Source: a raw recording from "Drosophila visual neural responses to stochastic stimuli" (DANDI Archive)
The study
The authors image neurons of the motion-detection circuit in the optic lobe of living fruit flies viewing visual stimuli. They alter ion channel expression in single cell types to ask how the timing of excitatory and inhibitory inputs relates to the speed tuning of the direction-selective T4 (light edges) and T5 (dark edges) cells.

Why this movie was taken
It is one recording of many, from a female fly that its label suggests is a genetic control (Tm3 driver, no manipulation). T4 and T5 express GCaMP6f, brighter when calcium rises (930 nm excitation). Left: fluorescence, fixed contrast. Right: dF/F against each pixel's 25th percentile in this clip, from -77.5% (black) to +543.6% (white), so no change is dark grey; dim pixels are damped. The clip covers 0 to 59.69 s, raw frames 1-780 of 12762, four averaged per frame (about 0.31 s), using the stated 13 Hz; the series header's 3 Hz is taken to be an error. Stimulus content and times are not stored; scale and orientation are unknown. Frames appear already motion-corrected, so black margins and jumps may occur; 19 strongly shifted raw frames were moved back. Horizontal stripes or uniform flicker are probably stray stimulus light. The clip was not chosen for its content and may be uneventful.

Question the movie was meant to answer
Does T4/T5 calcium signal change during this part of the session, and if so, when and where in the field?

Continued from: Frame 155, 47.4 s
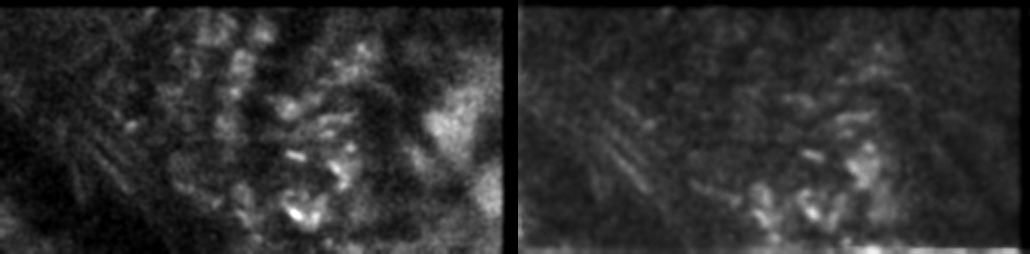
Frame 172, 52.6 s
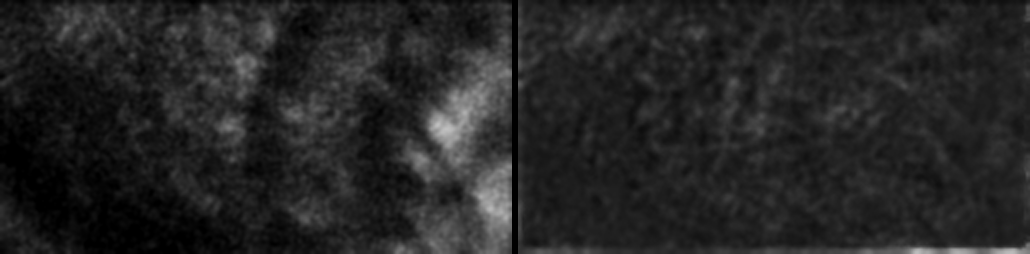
The T4/T5 population returns to resting calcium after the wave and stays quiet, as expected once an edge has left these columns. By 48.3 s the lowest active boutons and the rod-shaped process have dropped to near background, leaving only weakly raised strips across the dark gap, which are gone by 49.2 s. The row of boutons bordering the gap stays recognisable throughout this fall, so the loss of signal is mainly calcium clearing, not the whole plane moving away.

Later changes look like tissue movement. At 49.5 s dF/F rises diffusely over the whole neuropil while a round body in the large masses brightens and the masses change shape. A looped process across the gap is faintly raised at 49.8 s, just as a bundle of parallel neurites appears at the far upper side. The bundle lasts until 51.7 s and fades as fine processes blur at 52.6 s.

The four waves began near 11, 23.5, 33.5 and 45.5 s with quieter spells between. Five other flies imaged in the same project also brighten near 11 to 12 and 33 s, and most of them near 24 and 46 s, so these responses are very probably driven by a shared stimulus sequence and not spontaneous.

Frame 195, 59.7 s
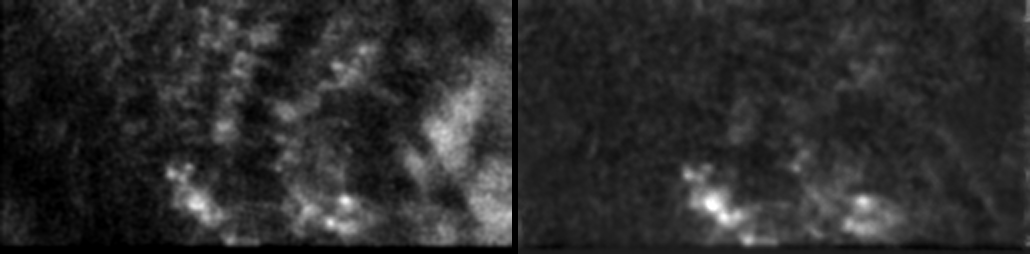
T4/T5 processes on both sides of the dark gap now begin a fifth calcium response, which starts at the lower edge of the field and is already moving up. At 59.4 s a few boutons at the very edge rise on both sides, more strongly across the gap. By 59.7 s a compact bouton group slightly higher in the main neuropil reaches the top of the dF/F range and its partner has spread, although both places were near background through 57.2 s. The active boutons lie much where the first wave stood at 11.4 to 11.7 s, in the strip away from the gap, so this is probably a third upward-moving edge exciting the same columns. With two frames before the clip ends, the direction is likely but not certain. The row of boutons bordering the gap and the large masses are back in their familiar positions, so local calcium entry is likelier than tissue movement.

Before this the population stays quiet, with a weak rise in the bordering boutons at 53.8 to 55.1 s and a few bright boutons on the far side of the neuropil near 57 s, arriving with neurites. At 58.5 s the bordering boutons brighten more strongly, but parallel neurites appear, the whole field has shifted and dF/F drops around the large masses, so the fly has moved. That episode is not clear activity.

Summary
T4 and T5 cells compare inputs from neighbouring points of visual space and, from other work, send their axons to four direction-specific lobula plate layers [PMC5582866]. Here GCaMP6f reports mostly resting calcium, interrupted by local responses that probably reflect edges crossing retinotopic columns. The first wave began near 11 s low on both sides of the dark gap and climbed the main neuropil until about 12.9 s, with a weakening partner; its end clusters then faded in place to about 110% dF/F by 15.1 s. A second climbed a similar path from 23.7 s to about 25.5 s, with processes across the gap advancing in step. A third ran the opposite way, from 33.8 to 35.4 s, with only a faint partner. A fourth travelled in that reversed direction on both sides from 45.5 to 47.4 s and cleared by about 48.3 s. A fifth began at the lower edge at 59.4 s and was probably climbing at 59.7 s. Each complete wave advanced across the field in roughly 1.5 s. Between waves, tissue movement repeatedly changed the plane, notably near 1–5, 20–23, 36–39, 49–50 and 58 s.

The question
Yes, T4/T5 calcium signal changes, but the movie answers only partly. When and where are fairly clear: ordered rises cross the main neuropil at 11.4–12.9, 23.7–25.2, 33.8–35.4 and 45.5–47.4 s, and a fifth starts at 59.4 s. Upward waves run mainly in the strip away from the gap, downward ones in the row bordering it. The second and fourth waves, and the starts of the first and fifth, also rise clearly across the gap. Five other flies respond at several of the same clip times, so the rises are very probably stimulus-driven. The 13.5 s frame shows the first wave's end clusters, which then decay in place; 43.1 s shows rest. The 33.5 s frame is ambiguous, because neurites arrive with the rise. Missing stimulus records, depth shifts and unidentified neuropils prevent firm attribution to particular edges, cell types or layers. One apparently unmanipulated fly cannot show how input timing sets speed tuning.

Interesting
First, opposite directions use adjacent strips of the main neuropil. Peak dF/F averages about 340 and 170% in the strip away from the gap during upward waves, against 90 and 70% during downward ones; the row bordering the gap shows the reverse. Another fly of this genotype shows the same arrangement. Neighbouring lobula plate layers with opposite preferred directions are the likeliest cause, so the main neuropil is probably lobula plate. Confidence in the separation is fairly high, in the anatomy moderate. Subtype-specific GCaMP and logged edges would test it.

Second, across the gap both directions use largely overlapping tissue, as intermingled dendrites would. That group follows the main one closely in waves two and four but weakly in waves one and three. It may be a dendritic layer holding only T4 or only T5, so that edges of one polarity leave it nearly silent. Confidence is moderate in the difference, since depth could hide a partner, and low in the cause. Volumetric imaging with T4- and T5-specific drivers and separate light and dark edges would help.

Third, the first wave's end clusters took over a second to fade, while boutons behind them dimmed faster. The wave kept its pace up to them, so a slowing edge is unlikely, but it may have stopped there, or these boutons may load more calcium or clear it slowly. The same boutons reappear whenever the tissue returns to this plane, so depth may also prolong the signal. Confidence is low. Repeated edges with stops at different positions, tracked with a calcium-insensitive red marker, would separate these.

